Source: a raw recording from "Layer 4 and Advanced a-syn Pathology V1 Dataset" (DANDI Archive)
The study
Alpha-synuclein preformed fibrils, which seed Lewy-like aggregates, were injected into mouse primary visual cortex (V1), and neuronal calcium was imaged there in vivo: layer 4 at 3-6 months after injection, and another mouse line at an advanced stage. The files do not state each mouse's injection, so this mouse may have had fibrils or be a control.

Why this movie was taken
It is one of many runs collected to follow V1 activity; nobody chose it for what it shows. A live Scnn1a-Cre:GCaMP8s mouse was imaged by two-photon at 5 months, in a run labelled DG, read as drifting gratings; stimulus times are not stored. GCaMP8s, targeted mainly to layer 4 excitatory neurons, brightens when they fire and does not label aggregates. Left: fluorescence, fixed contrast. Right: dF/F of the same field against each pixel's 30th percentile in this clip, black 0% to white +97%; fine speckle is noise, embossed edges are tissue motion. The clip is 150 frames over 59.6 s, from raw frames 900-1499 of 1500 (10 Hz), 4 averaged per frame, so fast events are blurred. Frames were rigidly aligned and smoothed; bleaching was not corrected. Scale not recorded; the view may be rotated or mirrored.

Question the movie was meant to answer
Which cells, if any, change in calcium signal during the run, when, and how are any changes distributed across the field and in time?

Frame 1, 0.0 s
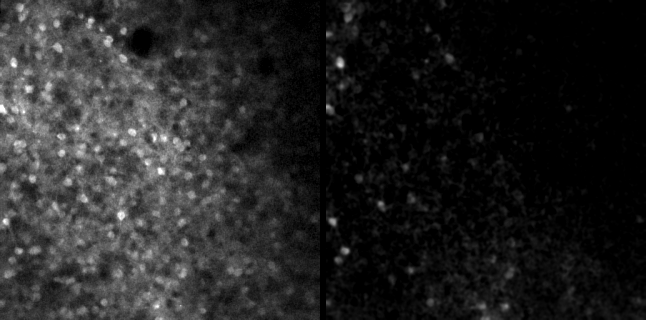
These are mostly layer 4 excitatory neurons of primary visual cortex, the main cortical targets of visual thalamic axons. When thalamic and recurrent inputs drive such a cell to spike, voltage-gated channels admit calcium, which binds GCaMP8s and brightens it; pumps and buffers then clear the calcium, usually within about a second. The somata lie packed in a hazy neuropil of labelled dendrites and axons. The round, unlabelled gap is probably a blood vessel cut across, and the smaller dark spots are probably unlabelled or weakly expressing cells. Labelling fades toward one side, through weaker expression, a different depth or poorer optical access, so quiet there cannot be read as silence.

The run probably presents drifting gratings, which in V1 typically recruit subsets of neurons tuned to orientation and direction. It asks which cells respond and whether they act together; alpha-synuclein itself is not visible, and this mouse may be a control.

At this moment activity is sparse. Perhaps a dozen or so scattered somata stand clearly above their own baseline, the strongest in the densely labelled region, while many cells bright in raw fluorescence show little dF/F, so their brightness probably reflects indicator content or resting calcium. A faint, diffuse rise in part of the field may be weak neuropil activity or noise.

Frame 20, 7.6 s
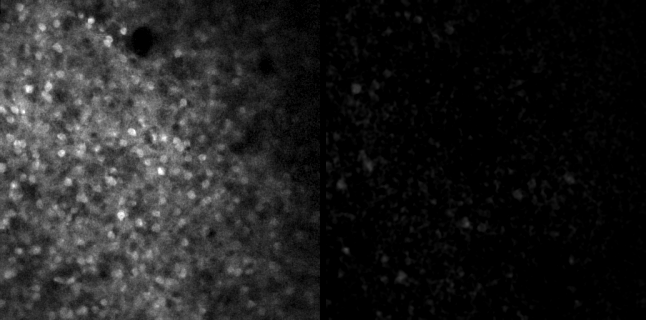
The active set of layer 4 neurons turns over, falls silent and then stirs briefly. Most somata raised at the start fade within about three seconds, as expected once firing stops and pumps clear calcium. They do not fade in step: in one adjacent pair, both cells are still raised at 1.2 s but only one stands out at 2.4 s. Another soma, near the middle of the labelled tissue, jumps up at 0.8 s, stays raised to about 2.4 s and then drops back. Signals held over a second or more suggest repeated spiking rather than one brief burst.

A diffuse rise at 0.8-1.2 s may be shared neuropil input; the haze near 3 s is full of dark cell-shaped gaps as raw contrast drops, and the streaky texture at 4.0 s is mostly tissue motion. From 4.8 to 5.6 s almost no soma stands above baseline. At 6.0 s a handful of somata rise with a weak field-wide signal and are mostly gone 0.4 s later, and by 7.6 s only a few different somata are weakly raised. Such turnover would fit a change or pause of grating, or spontaneous fluctuation; without stimulus times these cannot be separated.

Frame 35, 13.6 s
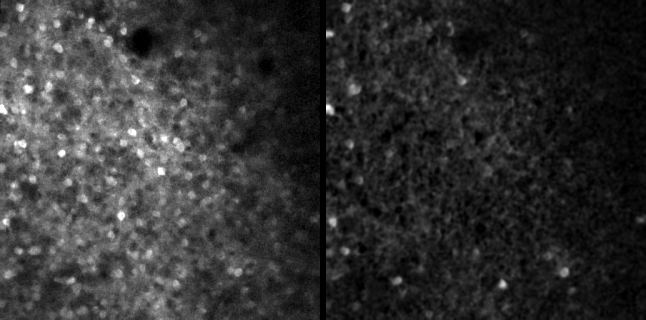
The layer 4 population becomes active again in two loose waves, around 9.6-10.0 s and again at 13.2-13.6 s, with near silence at 10.8-11.2 and 12.4-12.8 s apart from a few cells. At each wave a scattered minority of somata rises together with a diffuse signal that lifts the whole field by about 7% and then 10%. At 13.6 s raw somata stay in focus, so this is probably shared dendritic and axonal activity; the vessel is too dark in this display to show whether image brightness itself changed. The streaks at 9.6 and 11.6 s are largely small sideways motion.

Some neurons take part twice: one soma, already weakly raised before the first wave, is strongest at 9.6 s, is lost at 12.8 s and returns at 13.6 s. Another follows its own course: it is silent at 11.2 s, jumps up at 11.6 s, peaks at 12.0 s while its neighbours are quiet, is still raised at 12.8 s and nearly gone by 13.6 s. Its bright rim around a dimmer centre fits GCaMP8s excluded from the nucleus. Repeated waves with partly shared membership would fit common thalamic drive, perhaps successive gratings, but two waves cannot establish stimulus locking.

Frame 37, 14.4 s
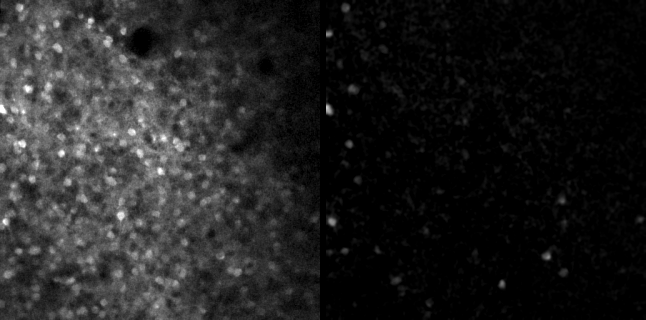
The second wave ends, with the diffuse neuropil signal collapsing faster than many of the active layer 4 somata. The haze is much weaker by 14.0 s and almost gone by 14.4 s, while several somata in the densely labelled region stay raised. Synchronous input has probably stopped, leaving a minority of cells still spiking or still clearing calcium. Thin dendrites and axons, with more membrane per volume, generally clear calcium faster than somata. A focus shift reversing could also remove the haze, but would not readily explain the cells' separate courses.

Those courses differ: a soma near the vessel is nearly lost by 14.0 s, while one deep in the labelled region barely fades. In the sparsely labelled part, one soma climbs from faint at 13.6 s to clearly raised at 14.4 s as its close neighbour declines. This opposite change suggests separate drive, perhaps different tuning, rather than local motion.

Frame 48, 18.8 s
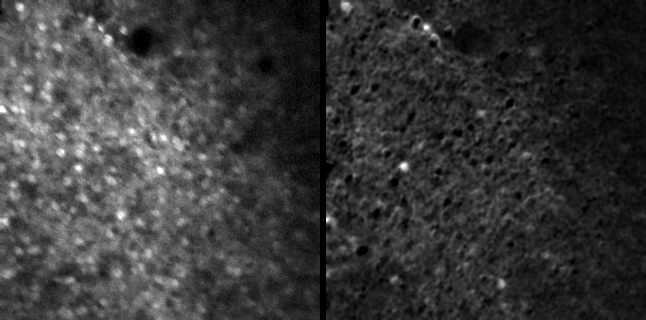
The layer 4 neurons finish the second wave, fall nearly silent, then reactivate in two further small waves. By 15.2 s most raised somata have faded, as expected when firing stops and calcium clears; the sparse-region soma that had climbed late outlasts most of them, then is lost by 16.0 s.

At 16.0 s scattered somata rise again with a weak field-wide signal of about 5%. Among them, a close pair that was faint at 14.4 s and lost at 15.2 s brightens strongly and then declines within about a second, suggesting renewed spiking. The field dims at 16.4-16.8 s, then brightens by about 6% at 17.2-17.6 s as a larger scattered group of some twenty somata joins. That group outlasts the haze: at 18.0 s it is still raised while the diffuse signal is already patchy. A soma beside the vessel is raised from 16.8 to 18.0 s, starting before the haze. Cells thus partly share the field-wide rises but keep their own timing, which fits common input with differing tuning, or spontaneous firing.

At 18.8 s, the much stronger haze cannot be read as another wave: raw fluorescence blurs and many somata become dark holes, indicating tissue displacement in depth. One newly bright soma had already risen at 18.4 s in a sharp image, so it is probably firing, although the displacement may exaggerate it.

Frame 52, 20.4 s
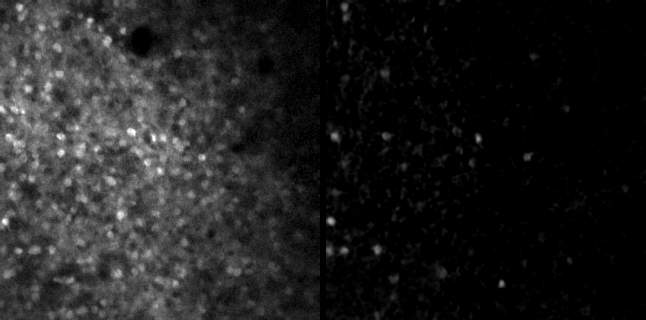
The tissue largely settles back into place, and a scattered set of layer 4 neurons emerges that was already active beneath the displacement. The haze drains away with the dark cell-shaped holes between 19.2 and 20.4 s as raw somata sharpen. This supports the earlier reading of that haze as mainly movement, though some real neuropil activity could be hidden in it.

Individual somata follow different courses. One on the flank of the dense region rises by 19.2 s, stays strong through 20.0 s and is fading at 20.4 s; another nearby is still raised then. Two more deep in the labelled region become clear only at 20.0 s and persist in the sharper image, so they are probably really firing, although their onset may have been masked. Such staggered activity suggests cell-specific drive, from tuning or spontaneous firing.

The bright soma of 18.8 s falls steadily from 19.2 s, while the tissue is still displaced, and is weak by 20.0 s. Its decline over about a second fits calcium clearance after a burst better than a return out of focus.

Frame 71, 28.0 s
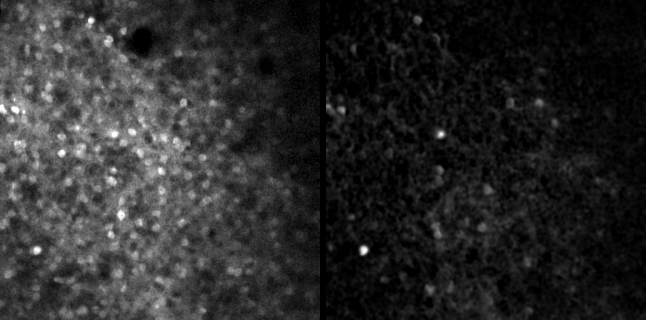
A new subset of layer 4 neurons takes over and keeps firing for several seconds. The group active at 20.4 s is partly replaced by 21.6 s, and at 22.8 s a smaller tissue displacement brings back cell-shaped dark holes in the haze. By 24.0 s two widely separated somata in the densely labelled region are strongly raised. Both also brighten in raw fluorescence and still stand out at 28.0 s, so this is firing rather than movement.

GCaMP8s normally decays within about a second, so four seconds of signal implies repeated spiking. Both cells waver, but not together: one dips at 26.8 s and the other at 27.6 s, when the first has already recovered, and both are strong again at 28.0 s. Separate dips point to each cell's own firing rather than one shared pause in input.

Around them, nearly twenty somata are raised at 25.2-26.0 s, with a diffuse signal strongest over part of the labelled region, and most fade by 26.8 s. Other cells keep their own timing: a soma on the dense region's flank builds from 25.2 s, holds through 26.8 s and is nearly lost at 28.0 s. Such scattered co-activity fits the intermixed orientation tuning known in mouse V1, perhaps under one grating, but spontaneous firing remains possible.

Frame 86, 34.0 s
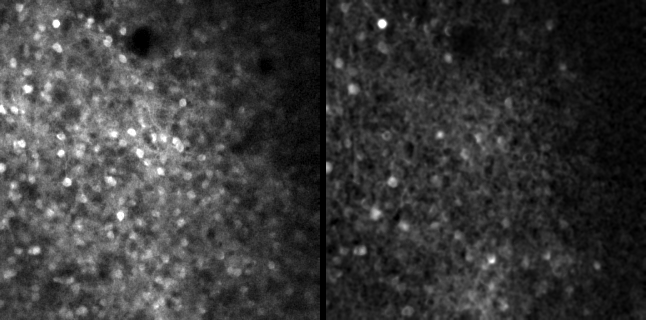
The two long-active layer 4 neurons finally wind down, at different times, as a new group of cells takes over. The more central one is strong through 30.4 s, then clearly weaker and still modestly raised at 34.0 s. The other stays strong through 32.0 s, apart from a brief dip at 29.6 s, and then declines by 34.0 s. Eight seconds or so of signal in that cell means spiking was renewed repeatedly, and the separate endings weaken the idea of one shared input. Such persistence alone is not evidence of pathology.

The whole field also brightens briefly by about 10% at 28.4 and again at 30.0 s with the somata in focus, while both cells stay high between these rises, so their signal does not simply follow the background. Recruitment is staggered: a soma deep in the labelled region is raised from about 29.2 to 33.2 s, while another, barely raised at 32.0 s, is strongly active by 32.4-32.8 s and holds at 34.0 s, brightening in raw fluorescence too. More somata then join amid a stronger diffuse rise of about 16% in which raw somata stay sharp, so this is probably another wave with shared neuropil activity.

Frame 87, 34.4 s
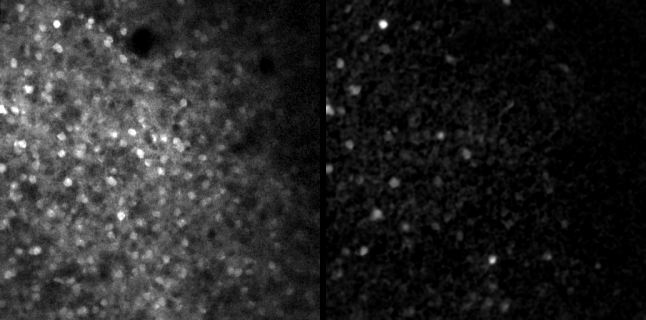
The diffuse signal collapses within 0.4 s, leaving a scattered minority of layer 4 somata still raised. The two strongest, far apart in the labelled tissue, barely fade, and several weaker ones also persist. These cells are probably still spiking or holding calcium from spikes just fired, since their signals stay compact and round without the haze.

Other somata fade with the haze: a neighbouring pair in the central labelled region is nearly lost, while a soma just beside it remains clear. This selective survival suggests that the cells' calcium follows their own firing rather than the background.

The drop is not too fast for the indicator, which loses half its signal in about 0.2 s in fly neurons (PMC10060165). The tissue also keeps its focus and position from 33.6 to 34.4 s, with silent somata rising almost as much as the neuropil between them. A brief synchronous volley in dendrites and axons that then stopped is therefore the likeliest source of the haze; a change in overall image brightness cannot be excluded, but displacement in depth is unlikely.

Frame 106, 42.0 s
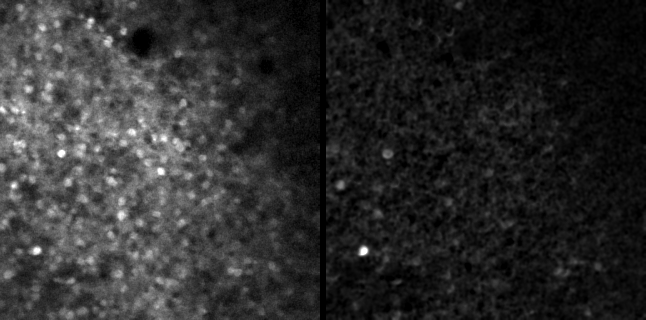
The active layer 4 group gives way to a brief regional burst and then winds down cell by cell. The field brightens at 36.0 s, and at 37.6 s a larger event peaks: about two dozen somata, many of them toward the sparse side, are raised by 38.0 s, with diffuse signal strongest around them. The sparse side brightens by about 19% against 8% in the dense region, with somata in focus, so this is probably locally shared input. A soma in the sparse region jumps from silence to be among the strongest. Most of these cells fade by 38.8 s, as expected after a short burst.

The two somata that outlasted the collapse at 34.4 s separate: one, far from the vessel, weakens by 36.8 s and is nearly lost by 38.4 s, while the other is strong through the burst and fades only by 39.6-40.0 s. A third, in the densely labelled region, peaks near 36.0 s and declines until it is faint at 42.0 s, far too slowly for GCaMP8s clearance after one burst, so firing probably dwindled gradually.

Activity is lowest near 41.2-41.6 s. By 42.0 s a neighbour in the dense region shows a cytoplasmic ring, and another soma, faint at 40.8 s, becomes by far the strongest, bright in raw fluorescence too: renewed, probably high-rate spiking. Such isolated recruitment suggests cell-specific drive or spontaneous firing.

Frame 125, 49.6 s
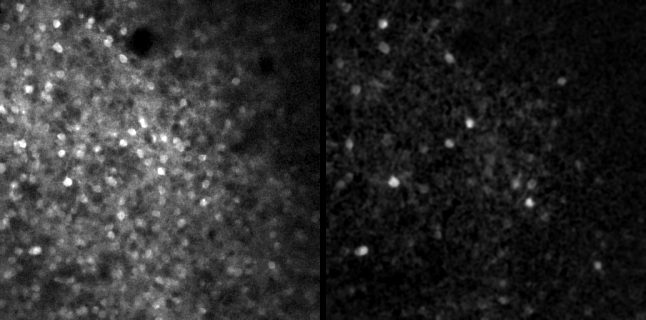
The layer 4 population builds a strong local burst, then passes activity to other cells. The ringed soma of 42.0 s peaks by 43.2 s, while the rest of the field is quiet. At 44.4 s a group of somata steps up together within 0.4 s, led by a central soma that is strongly raised; by 45.6 s it is very bright, with thin processes radiating from it. Calcium has therefore probably risen in its proximal dendrites, through back-propagating spikes, synaptic input or both.

A second soma nearer the sparse side, modest at 44.4 s, peaks at 45.6-46.0 s, along with a third and smaller neighbours and patchy neuropil. Raw fluorescence brightens in the same cluster and stays sharp, favouring real, partly shared input over a focus shift. By 47.2 s the haze is gone and the second soma much weaker, but the central one stays bright and fades later, suggesting longer firing.

Another soma with a visible process takes over by 48.4 s. At 49.6 s a scattered group joins, including cells near the vessel and in the sparse region. The strongest soma of 42.0 s stays raised for several seconds, its signal broadening from about 44.0 s, probably because an adjoining cell joined; it wanes to a weak signal at 48.8-49.2 s and rebounds at 49.6 s.

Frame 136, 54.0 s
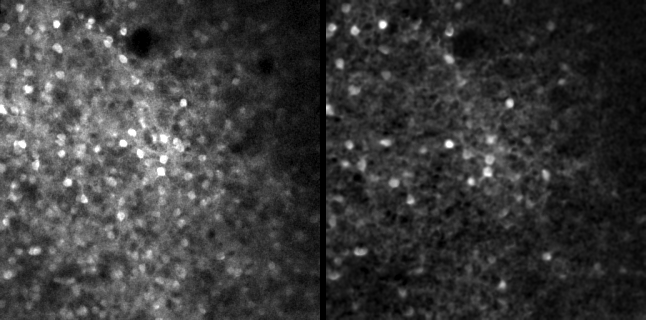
The layer 4 population drops briefly, then recruits the largest ensemble so far. At 50.4 s most signals weaken together and the neuropil falls to baseline or below; the image stays sharp, so reduced shared activity is more likely than a focus shift.

Between 50.8 and 51.6 s the number of somata standing clearly above their surroundings roughly triples, from about 11 to 32. Three separated somata lead by 51.2 s, brightening in raw fluorescence too, and they are the same three that dominated the burst at 45.6 s. Their joint return within 0.4 s fits rapid spiking under a common drive that recurs, perhaps a repeated or similar grating. The neuropil brightens most around these cells, and threads of signal between them are probably active dendrites and axons. The haze clears by 52.0 s but all three persist, weakening by 54.0 s, so firing was renewed beyond onset. Meanwhile, a soma toward the sparse side that was strong at 49.6 s drops sharply by 51.2 s.

The diffuse signal returns at 52.8 and 54.0 s. At 54.0 s a compact cluster beside the central soma and several cells deeper in the labelled region join. Raw somata stay sharp, and the dark cell-shaped gaps in the haze are probably silent somata that rise less than the neuropil around them.

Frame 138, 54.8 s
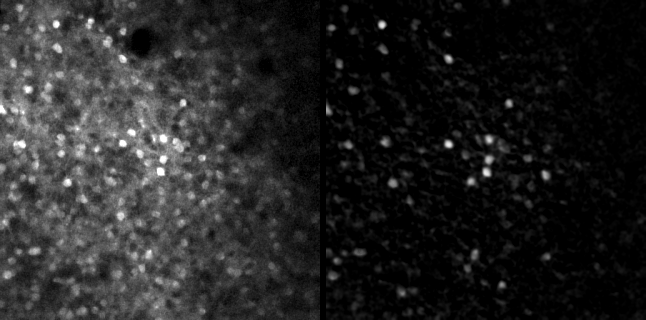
The central cluster of layer 4 neurons reaches its peak as the surrounding diffuse signal is already falling, then starts to decline. Between 54.0 and 54.4 s, three closely stacked somata brighten strongly while the haze weakens. This opposite change favours renewed spiking in these cells over a rise in background or focus, and fine processes visible beside them may be active dendrites or axons. Nearby cells probably share some drive, although closeness alone does not show that they are connected.

By 54.8 s the haze is almost gone, yet the cluster and the long-active soma beside it remain clearly raised, only weaker, as expected if calcium is clearing or firing is slowing. A soma next to the vessel also peaks at 54.4 s, whereas another at the vessel's edge is nearly lost. Far from the vessel, two adjacent somata emerge as the haze fades, so recruitment is still cell-specific. Raw somata stay in focus as the field-wide haze drains over 0.8 s, so it probably reflects fading neuropil activity rather than tissue displacement; a change in overall image brightness cannot be excluded.

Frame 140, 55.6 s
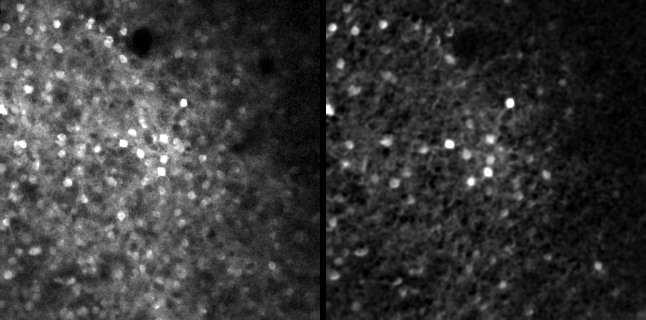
The layer 4 ensemble fires again rather than winding down, and its members separate. In the central stack of three somata, the upper two weaken by 55.2 s while the lowest stays strong, so the decline at 54.8 s was not the end of activity for the whole cluster. By 55.6 s that cell, its close neighbour and another soma deeper in the labelled region are all brighter, implying renewed spiking, probably under partly shared drive.

A soma between the vessel and the cluster, one of the three that lit up at 51.2 s, also recovers: dimmed at 54.8 s, it is very bright again by 55.6 s, and raw fluorescence rises too. A thin process leads from it toward the cluster, probably a proximal dendrite now carrying calcium. In the sparse region, a soma emerges faintly at 55.2 s and clearly at 55.6 s, while two adjacent somata far from the vessel fade.

The haze returns with raw somata still in focus, so it is probably mostly neuropil activity. Crescent edges near the vessel mark a sideways shift far smaller than a cell, which can distort cell edges but not brighten the whole field.

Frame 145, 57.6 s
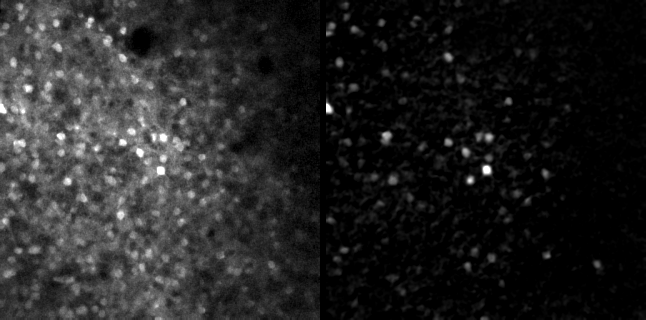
The layer 4 ensemble stays broad while its members go separate ways. Roughly forty somata stand clearly above their surroundings at 57.2-57.6 s, as many as at 56.0 s. The soma between the vessel and the cluster is very bright until 56.0 s, steps down at 56.4 s, holds there to 57.2 s and halves by 57.6 s, so weaker spiking probably continued before calcium cleared. The long-active soma beside the cluster likewise holds to 57.2 s and then drops. By contrast, the lowest cell of the central stack remains bright throughout, so it is probably still spiking; display saturation could hide changes in its rate.

Recruitment also continues: a soma beside the stack's uppermost cell appears at 56.4 s and is clearest at 57.2 s, when a group deeper in the labelled region also strengthens. Shared drive alone would not readily explain these opposite courses.

The haze dips at 56.4 s, returns at 56.8 s and is nearly gone by 57.6 s, with raw somata in focus throughout. Fading neuropil activity probably explains it, and the loss of this background accounts for part of the final dimming of weaker cells.

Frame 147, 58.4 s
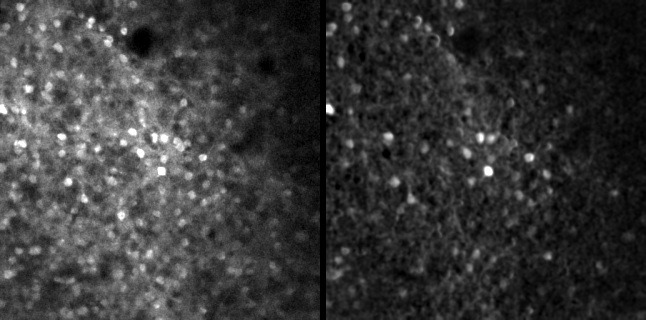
The layer 4 ensemble keeps shifting its firing among neighbouring cells. A soma on the sparse side of the central stack, barely raised at 57.6 s and faint at 58.0 s, is strongly active by 58.4 s and bright in raw fluorescence, so it has probably just fired a rapid burst. In the pair at the top of the stack, the weaker cell strengthens until it outshines its partner. The stack's lowest cell remains bright, probably still spiking, while its close neighbour holds through 58.0 s and then dims.

Deeper in the labelled region, a triangular soma emerges with thin processes, probably dendrites carrying calcium. A soma near the vessel and one in the sparse region fade. These opposite courses again favour cell-specific firing.

The whole field brightens by about 12% at 58.4 s with raw somata in focus, so shared neuropil activity probably contributes, although image brightness could also have changed. Crescent edges near the vessel come from a sideways shift much smaller than a cell, which could slightly sharpen or blur thin processes but does not produce the haze.

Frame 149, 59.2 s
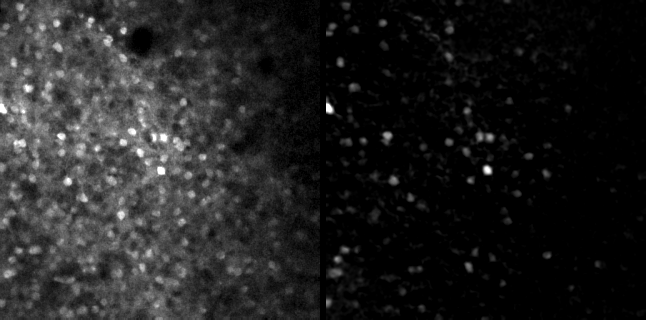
The layer 4 ensemble nears the end of the clip with its cells still on separate courses while the diffuse signal falls to baseline or below within 0.8 s. The sparse-side soma that burst at 58.4 s is already much weaker by 58.8 s and faint by 59.2 s, which fits a short burst followed by rapid calcium clearance. By contrast, the stack's lowest cell stays very bright in dF/F and raw fluorescence, so it is probably still spiking. In the pair at its top, the previously stronger cell fades first and the two become nearly equal.

One soma near the stack, nearly silent at 58.0 s and rising at 58.4 s, is strongest at 58.8 s as the haze thins, so it is firing on its own account. The triangular soma persists while its processes fade with the haze, as expected if thin dendrites clear calcium faster than the soma, though they may simply be too faint to see. Raw somata stay sharp and about as many cells as before stand above their surroundings, so the uniform dimming is probably a loss of shared neuropil signal rather than the ensemble falling silent or moving out of focus.

Across the clip, activity remains sparse and shifting; without stimulus times, tuning and spontaneous firing remain inseparable.

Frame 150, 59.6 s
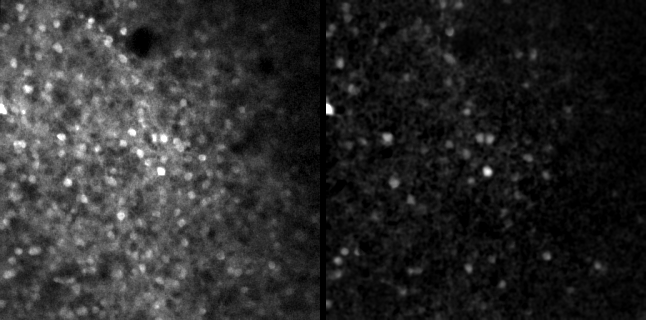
The layer 4 ensemble largely holds its pattern, with the strongest neurons still active as the clip ends. The stack's lowest cell stays brightest in its neighbourhood, in dF/F and raw fluorescence alike, so it is probably still spiking. The pair at the stack's top remains nearly equal, and a soma deeper in the labelled region barely changes. Weaker cells diverge: a soma in the upper dense region is lost, and one beyond the vessel, on the sparse side, becomes faintly visible. A step this short and small cannot separate modest firing from flicker.

The whole field brightens again by about 10% within 0.4 s with raw somata in focus. The vessel is too dark here to show whether image brightness changed, but displacement in depth is unlikely, so shared neuropil activity probably contributes. This quick rebound means the dimming at 59.2 s was probably not a lasting loss of shared input.

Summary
Layer 4 excitatory neurons combine thalamic and recurrent inputs. When they spike, calcium enters and brightens GCaMP8s until pumps and buffers clear it. Throughout the clip a sparse, changing minority of somata was active.

Initial activity faded to near silence at about 5 s, and loose waves followed near 9.6, 13.6, 16.0 and 17.6 s. From 18.8 to about 20 s, and more weakly at 22.8 s, tissue displacement produced much of the diffuse signal, but some cells fired beneath it. Two separated somata stayed raised from 24 s until about 30-32 s, implying renewed spiking. After recruitment at 32.8-34 s, a regional burst toward the sparse side peaked at 37.6-38.0 s, activity was lowest near 41.2-41.6 s, and one soma became very bright at 42 s. A group switched on together at 44.4 s and peaked at 45.6 s. After a dip at 50.4 s, the number of raised somata roughly tripled within 0.8 s from 50.8 s, led by the same three somata as at 45.6 s. Members then rose and fell separately, and the ensemble stayed broad to 59.6 s.

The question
The movie answers this partly. It clearly shows which somata change and roughly when: one isolated strong cell at 42.0 s, many scattered cells with a central cluster at 55.6 s, and a persisting subset at 59.6 s. Active cells lie mostly in the densely labelled region, with some near the vessel and in the sparse region, where weak labelling may hide others. Activity is staggered, with occasional shared rises, and is greatest in the last nine seconds. Brief field-wide rises of 5-16% recur. Those at 18.8-20 s come with blurred somata and are largely displacement. Most later ones, such as 34.0 and 54.0 s, keep somata in focus and probably include shared neuropil activity, although the vessel is too dark to rule out changes in image brightness. Stimulus locking, orientation tuning and any alpha-synuclein effect cannot be judged without stimulus times, treatment and controls. Averaging also hides fast onsets.

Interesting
First, some neurons stay raised for many seconds, notably from 24 to 32 s. This could reflect prolonged preferred drive, recurrent support or altered excitability. Persistence is fairly certain, its cause is not. Aligning full-rate traces to gratings and comparing fibril with control mice would test it.

Second, three separated somata rise together at 45.6 and again at 51.2 s, and their traces stay closely correlated over the clip (0.78-0.87). They may share tuning or local connections. I am fairly confident of the joint return, but it occurs only twice. Across all tracked cells, close neighbours were no more correlated than distant ones, and the recruited cells were not clustered beyond chance, so the visible central cluster may be coincidence; only weak spatial clustering of tuning is known in mouse V1 (PMC4974656). Repeated trials, neuropil-corrected correlations and targeted photostimulation of one cell would help.

Third, tissue displacement at 18.8 and 22.8 s is followed by newly apparent active cells. Animal movement and arousal might recruit them, but two episodes are weak evidence, displacement could merely mask earlier onsets, and the largest recruitment, at 51.2 s, came without comparable displacement. Synchronised running, pupil and stimulus records, with volumetric imaging or a calcium-insensitive reference marker, could separate these explanations.

